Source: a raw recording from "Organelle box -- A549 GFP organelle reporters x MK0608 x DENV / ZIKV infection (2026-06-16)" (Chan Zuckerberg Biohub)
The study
Live A549 human lung adenocarcinoma cells carrying one GFP organelle marker and one mCherry virus reporter are filmed with or without dengue or Zika virus, and with the replication inhibitor MK-0608 or its solvent DMSO.

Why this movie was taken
It is one of 16 fields of well C5 (Zika virus, DMSO vehicle), part of a systematic collection and not chosen for what it shows. Fields of one well may overlap. Top left: GFP-TOMM20, mitochondrial outer membrane (maximum projection, may not span the full cell depth). Top right: label-free phase, one plane. Bottom left: mCherry pAL17, a ZIKV translocation sensor; from general knowledge, such sensors are anchored in the endoplasmic reticulum and are designed to move to the nucleus when cut by viral protease. Bottom right: merge, GFP green, mCherry magenta. Spinning-disk confocal, 0.353 µm per pixel, gamma 0.7, fixed contrast; the brightest parts can saturate. Four frames, at 0, 6, 12 and 18 h after the first; filming began a few hours after virus addition (exact time and dose not given). Cells may move, divide or detach unseen between frames. No correction for bleaching, drift or focus.

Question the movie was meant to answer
Do the sensor's location, the mitochondria or the cells change over 18 h in the Zika-infected, vehicle-treated well, and if so, when and in which cells?

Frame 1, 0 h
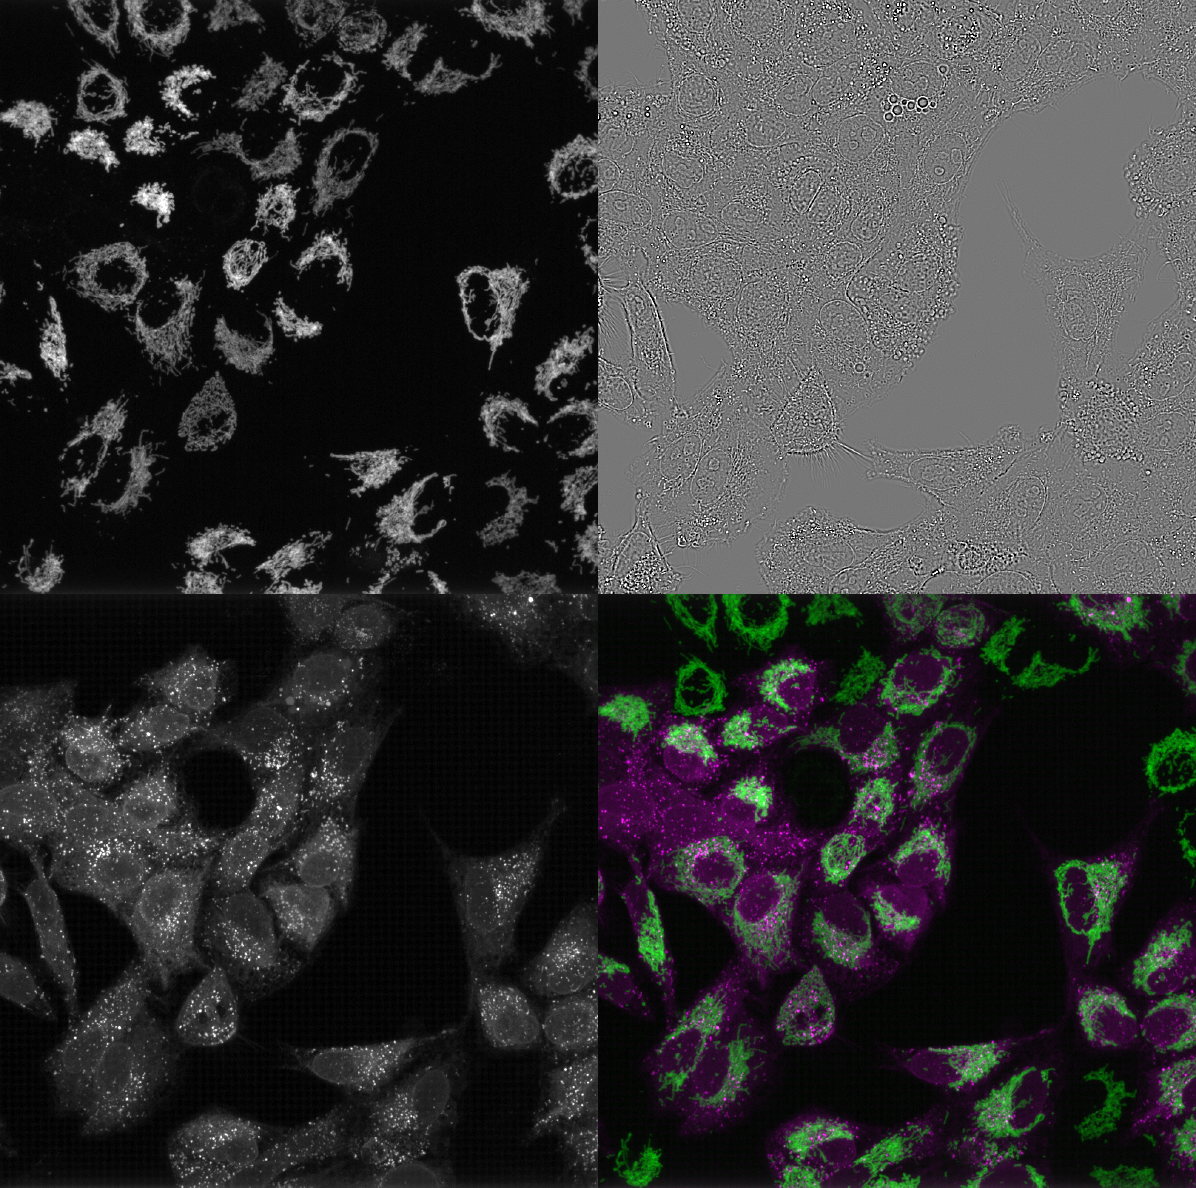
These are A549 lung epithelial cells, grown in islands with open gaps between them, early after Zika virus was added. TOMM20 marks the mitochondrial outer membrane. From other work, Zika translates its polyprotein at the endoplasmic reticulum, where the viral NS2B-NS3 protease cuts it and replication compartments form. The sensor probably exploits that step: in a related design, the fluorescent protein stays ER-anchored until the protease releases it, with its nuclear localisation signal, to enter the nucleus (PMC9640912). Because DMSO does not block replication, the film asks whether and in which cells this happens, and whether mitochondria or cell survival change with it.

At this point most cells look spread and intact, and their mitochondria form threadlike networks that ring the nucleus or gather on one side of it. Sensor-expressing cells carry it as a cytoplasmic haze that outlines many nuclear envelopes, as an ER-anchored protein would, with many bright puncta, possibly lysosomes or aggregates. Many of their nuclei already hold a smooth, moderate signal without standing far above the cytoplasm. Uninfected cells at the same time look alike, so this is the sensor's resting state, probably leakage or cytoplasm above and below the nucleus, and not a sign of infection. Several cells have mitochondria but little or no sensor, and a patch in the main island, where two nuclei lie pressed together, is almost dark for both markers; these cells cannot report protease activity. One teardrop-shaped cell with fine retraction fibres is partly contracted, for an unknown reason.

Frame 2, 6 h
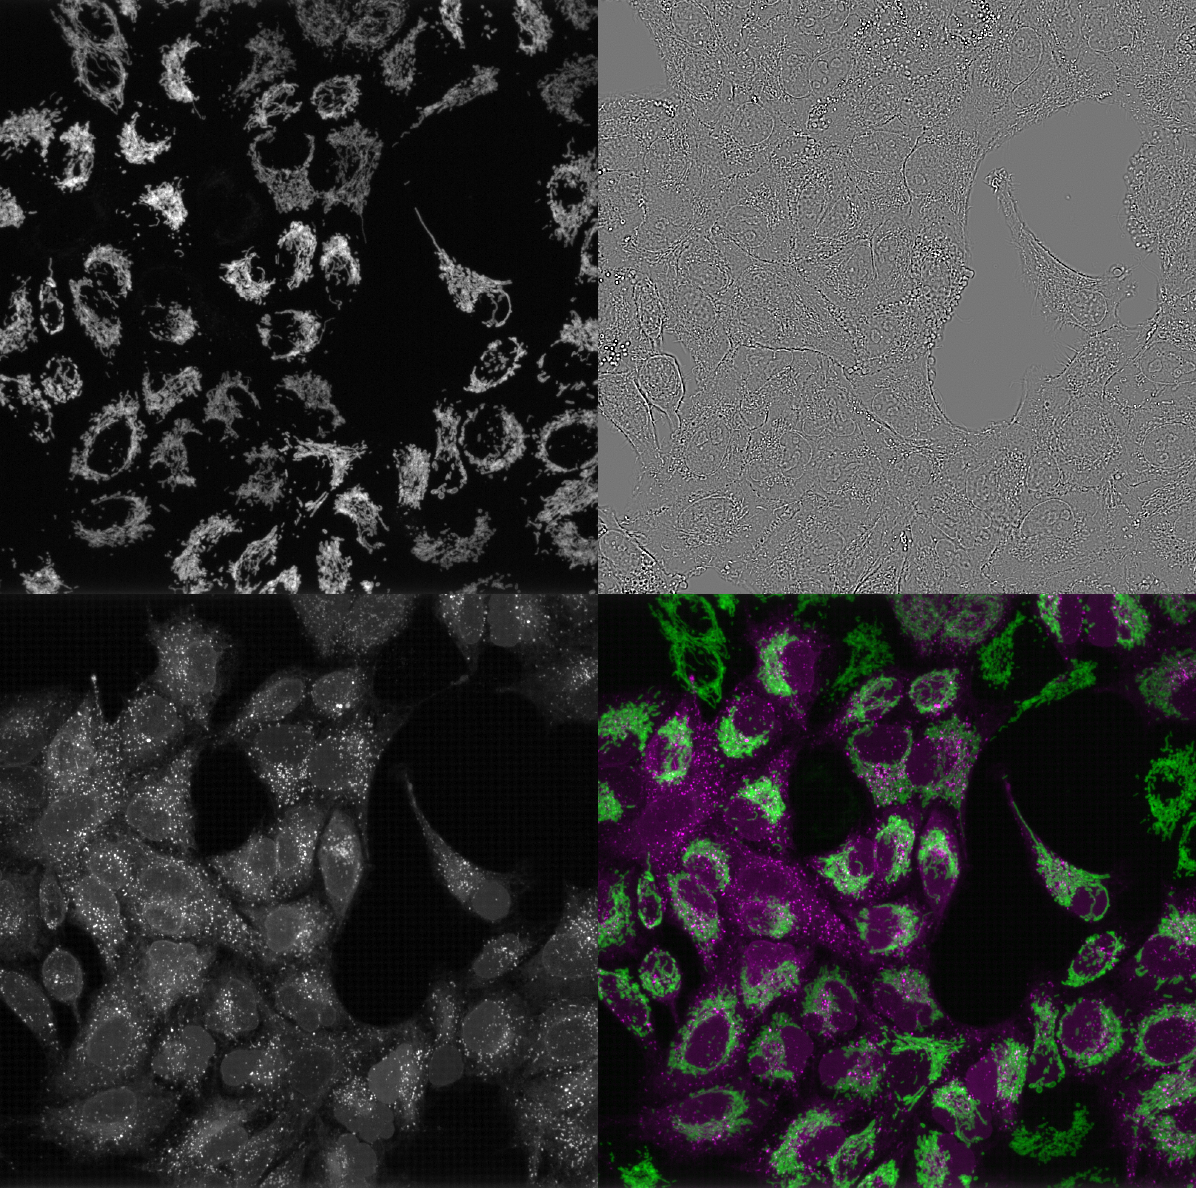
The A549 cells are still spreading and moving, with no widespread rounding or death, and cell-free space has roughly halved. The lower group has merged with the main island, and more mitochondrial networks now fill the junction, probably through migration and division. The isolated cell, probably the same one as before, has polarised: a long process carries mitochondria on one side, while its nucleus lies at the opposite end. The earlier teardrop cell can no longer be identified, so its fate is unknown.

The sensor still forms cytoplasmic haze and puncta, but several nuclei, mainly in the lower island and in the polarised cell, now stand out as smooth discs slightly above the nearby cytoplasm. Early protease cleavage would fit, but so would cytoplasm thinning around thick nuclei as cells spread; a few uninfected cells show nuclei just as distinct, and none here is strongly bright, so infection is not established. The patch lacking sensor remains dark, so its cells cannot report.

Mitochondria remain mostly threadlike. Some look shorter and plumper, but there is no general fragmentation or collapse.

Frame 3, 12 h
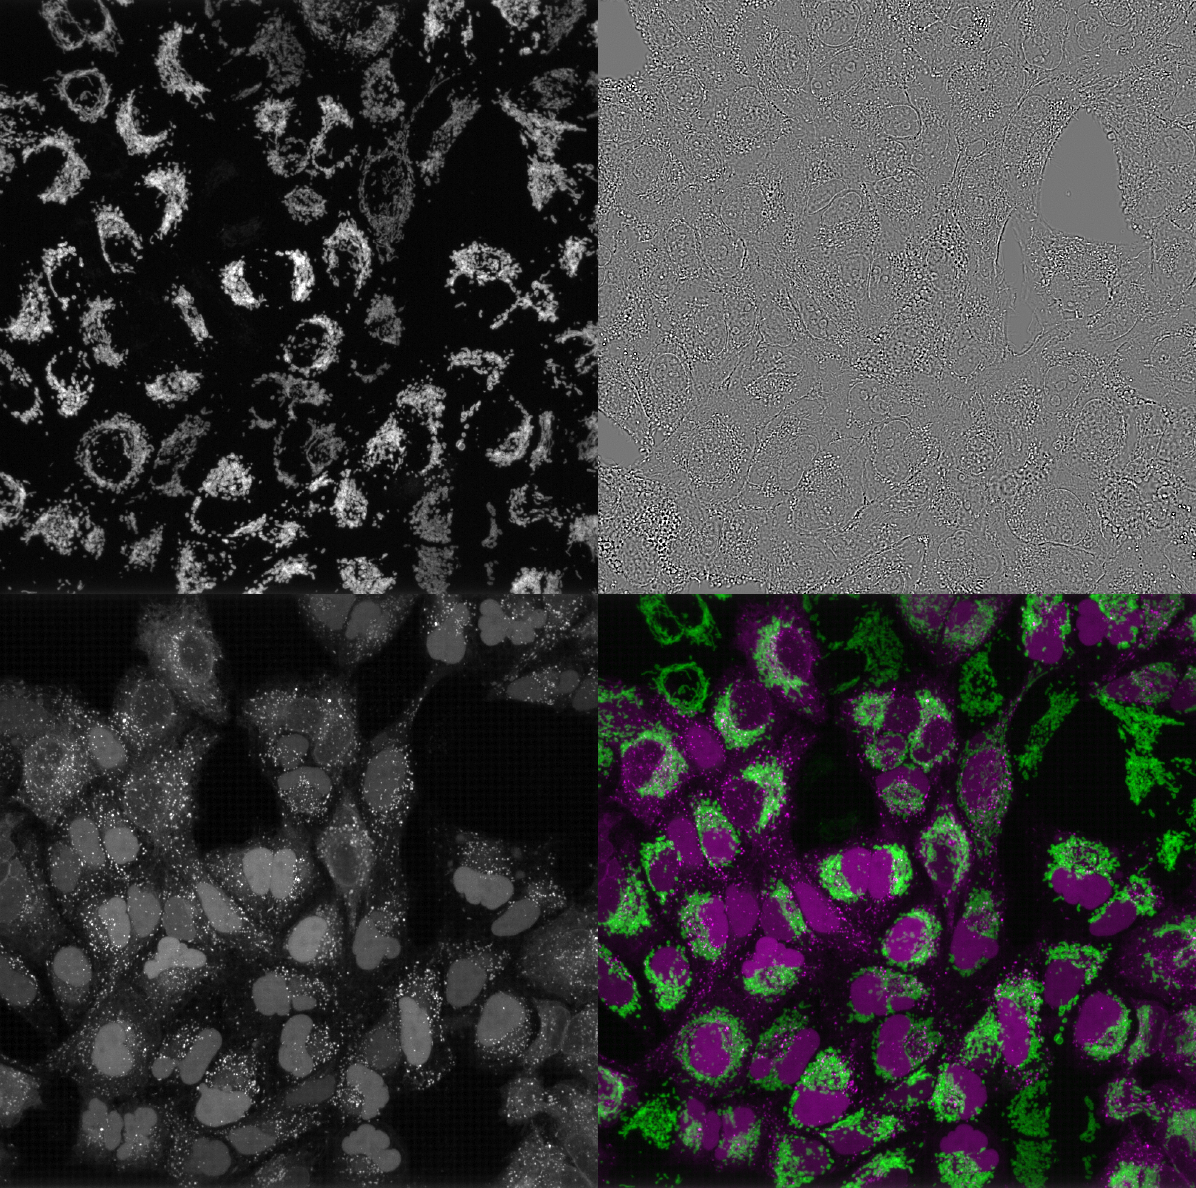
The sensor has now moved into the nucleus in many cells, mostly in the central and lower island but also in several along the upper edge. Their nuclei are smooth, about twenty of them at least twice as bright as the surrounding cytoplasm, whose haze has dimmed by roughly a third. That loss and gain together fit NS2B-NS3 releasing mCherry from its ER anchor better than thin cytoplasm does, and uninfected cells filmed to the same time do not make this shift. Some faint nuclei at 6 h may have been early cleavage, but cells cannot be followed surely enough across the gap to say. The response is uneven: some upper-island cells and a spindle-shaped cell in the centre still hold the sensor mainly in the cytoplasm, perhaps because they were infected later or not at all. Puncta persist, so not all the mCherry signal relocates.

Many responding nuclei look kidney-shaped, lobed or tightly paired. In other infected cells, the mature Zika replication compartment presses the nucleus into a concave bean shape (PMC8699624), but uninfected A549 cells also have some lobed nuclei, and binucleation or overlap could contribute.

Many mitochondria have become shorter and rounder, suggesting fission or swelling, while uninfected fields change little. Some sensor-negative cells show it too: they may be infected without reporting it, or respond to their surroundings, so the change cannot be tied to cleavage cell by cell. Cells stay spread and are closing the gap, without widespread death.

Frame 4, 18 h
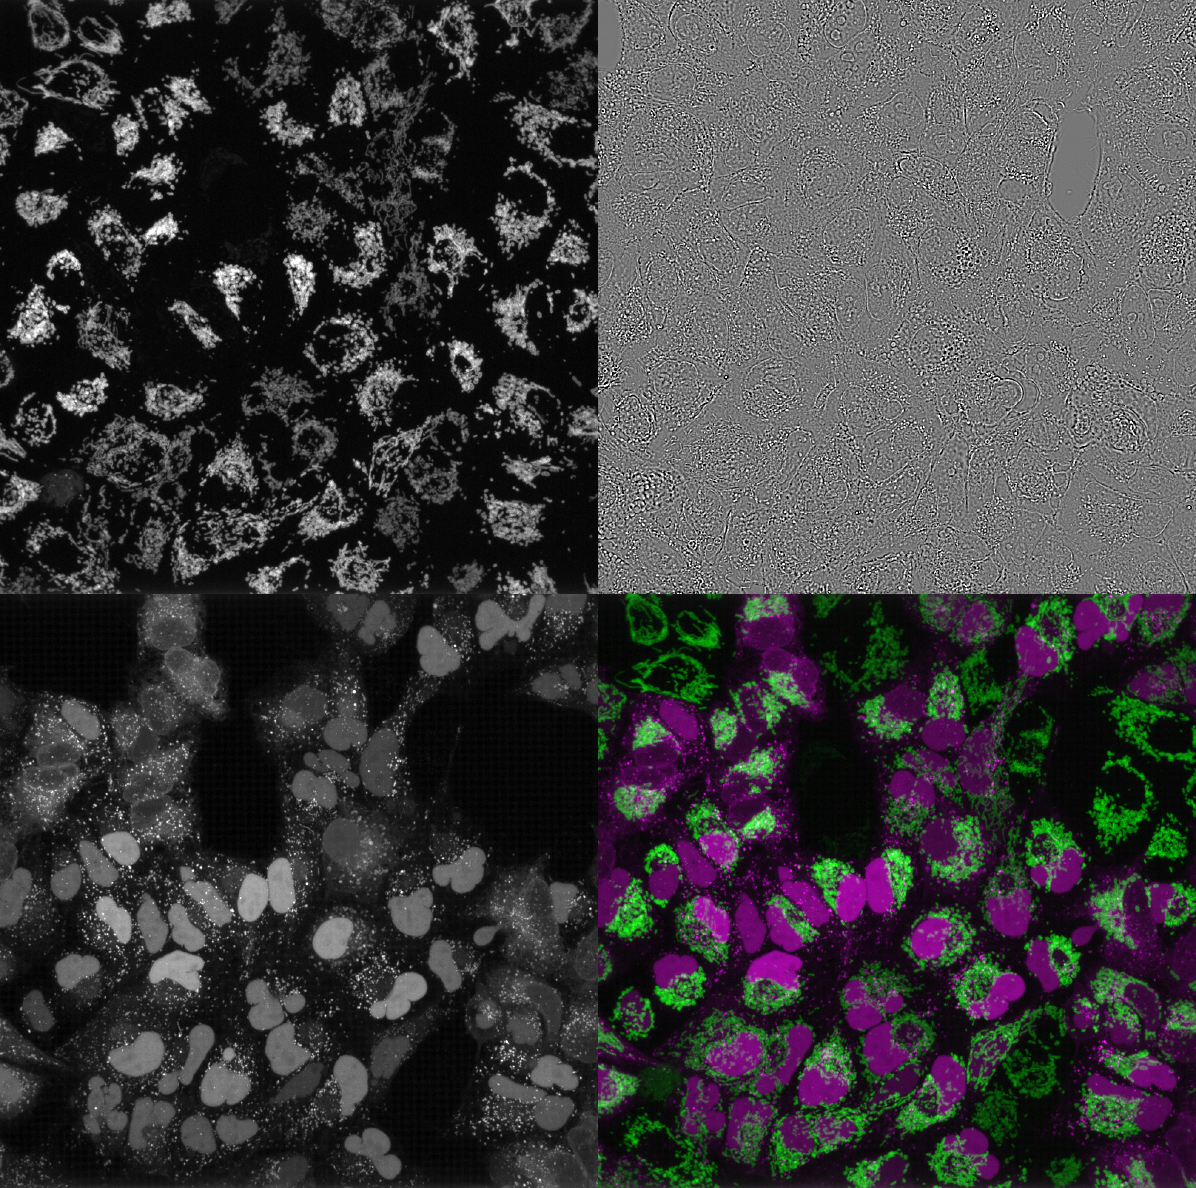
The sensor keeps collecting in nuclei across the central and lower island: five that could be matched to 12 h are about 25 to 50% brighter, while the cytoplasm around responders stays dim. Nuclei at least twice as bright as their surroundings have risen from about twenty to thirty. Continued protease cleavage and nuclear import would explain this. Some cells higher up have joined, but others there, and several in the lower island on the far side of the gap, still hold mostly cytoplasmic sensor, so the response remains asynchronous or some cells remain uninfected.

Many responding nuclei are kidney-shaped or lobed, often with mitochondria beside the indentation. An expanding perinuclear replication compartment could press on them, but no marker here shows one.

Mitochondria on the whole fragment no further than at 12 h but do not recover either. Responding cells hold compact caps or short rods, while several lower cells show longer, spread threads, so the shortening is sustained across the field without being uniform.

Cells, including sensor-negative ones, have nearly closed the gap. One rounded, coarsely granular body with diffuse GFP in the lower island is probably a dying cell, and a crescent nucleus is bent around rounded bodies on the far side, which may be engulfment; uninfected fields show similar cell-in-cell shapes. There is no widespread death, so nuclear relocation precedes any general cell loss in this field.

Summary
Zika's NS2B-NS3 protease cuts the viral polyprotein at the endoplasmic reticulum. The sensor should remain anchored there until cleaved, then release mCherry into the nucleus. At 0 h the A549 cells carried mostly cytoplasmic haze and puncta, with moderate signal over many nuclei, as uninfected cells do. By 6 h several nuclei stood out slightly, still within the range of uninfected cells, so any early cleavage is uncertain. By 12 h many cells, mainly in the central and lower island and along the upper edge, had smooth bright nuclei and dimmer cytoplasm. By 18 h matched nuclei were 25 to 50% brighter still and more cells had joined, but some upper-island cells and several across the gap still held mostly cytoplasmic sensor. This spread of timing suggests unequal infection, later infection or different sensor levels. Mitochondria went from mainly threadlike networks to shorter, rounder forms in many cells by 12 h, and on the whole stayed short at 18 h, with longer threads in some cells. Meanwhile the cells moved, filled the gaps and stayed spread.

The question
Yes for the sensor. Nuclear accumulation is uncertain at 6 h, evident in about twenty cells at 12 h, and stronger and in about thirty at 18 h. A second field of this well behaves the same way, three uninfected fields show no such rise through 18 h, and one MK-0608-treated Zika field shows a later, smaller response. Zika-driven protease cleavage is therefore the best explanation, although few wells were compared and MK-0608 does not abolish the response. Several sensor-expressing cells do not respond, and sensor-negative cells cannot report. Mitochondria shorten modestly between 0 and 12 h in both fields of this well, while uninfected fields change little, so an effect of infection is likely. It is not shown cell by cell, because sensor-negative cells also shortened at 12 h. Zika fragments mitochondria in neural cells by 24 h (PMC7785723). Cells crowd together and many nuclei look lobed by 12 h, without widespread death, though individual losses could be missed and one cell was probably dying at 18 h.

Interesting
1. Many responding nuclei are kidney-shaped or lobed at 12 and 18 h, often with mitochondria beside the hollow. A replication compartment may be pressing on them, as seen in other Zika-infected cells (PMC8699624). I am moderately sure of the shapes but unsure of the cause: some uninfected A549 nuclei are lobed too, nuclear sensor makes outlines easier to see, and binucleation or overlap could contribute. Label DNA from the start, compare nuclear shape with uninfected wells, and stain NS3 or double-stranded RNA.

2. Puncta persist in cells with bright nuclei, and uninfected cells have them too, so they are not made by infection. They may be lysosomes holding mCherry, which keeps fluorescing there (PMC3931630), or aggregates the protease cannot reach. Persistence is clear, identity is a guess. Test with LAMP1 or an ER marker, and blot for cut and uncut sensor.

3. Responders and non-responders form loose neighbourhoods. Local spread, related cells or unequal sensor expression could explain this. Confidence is low with six-hour gaps and no test against chance. Track cells at shorter intervals, stain viral antigen afterwards, and test whether neighbours respond together more often than chance, with and without neutralising antibody added after entry.

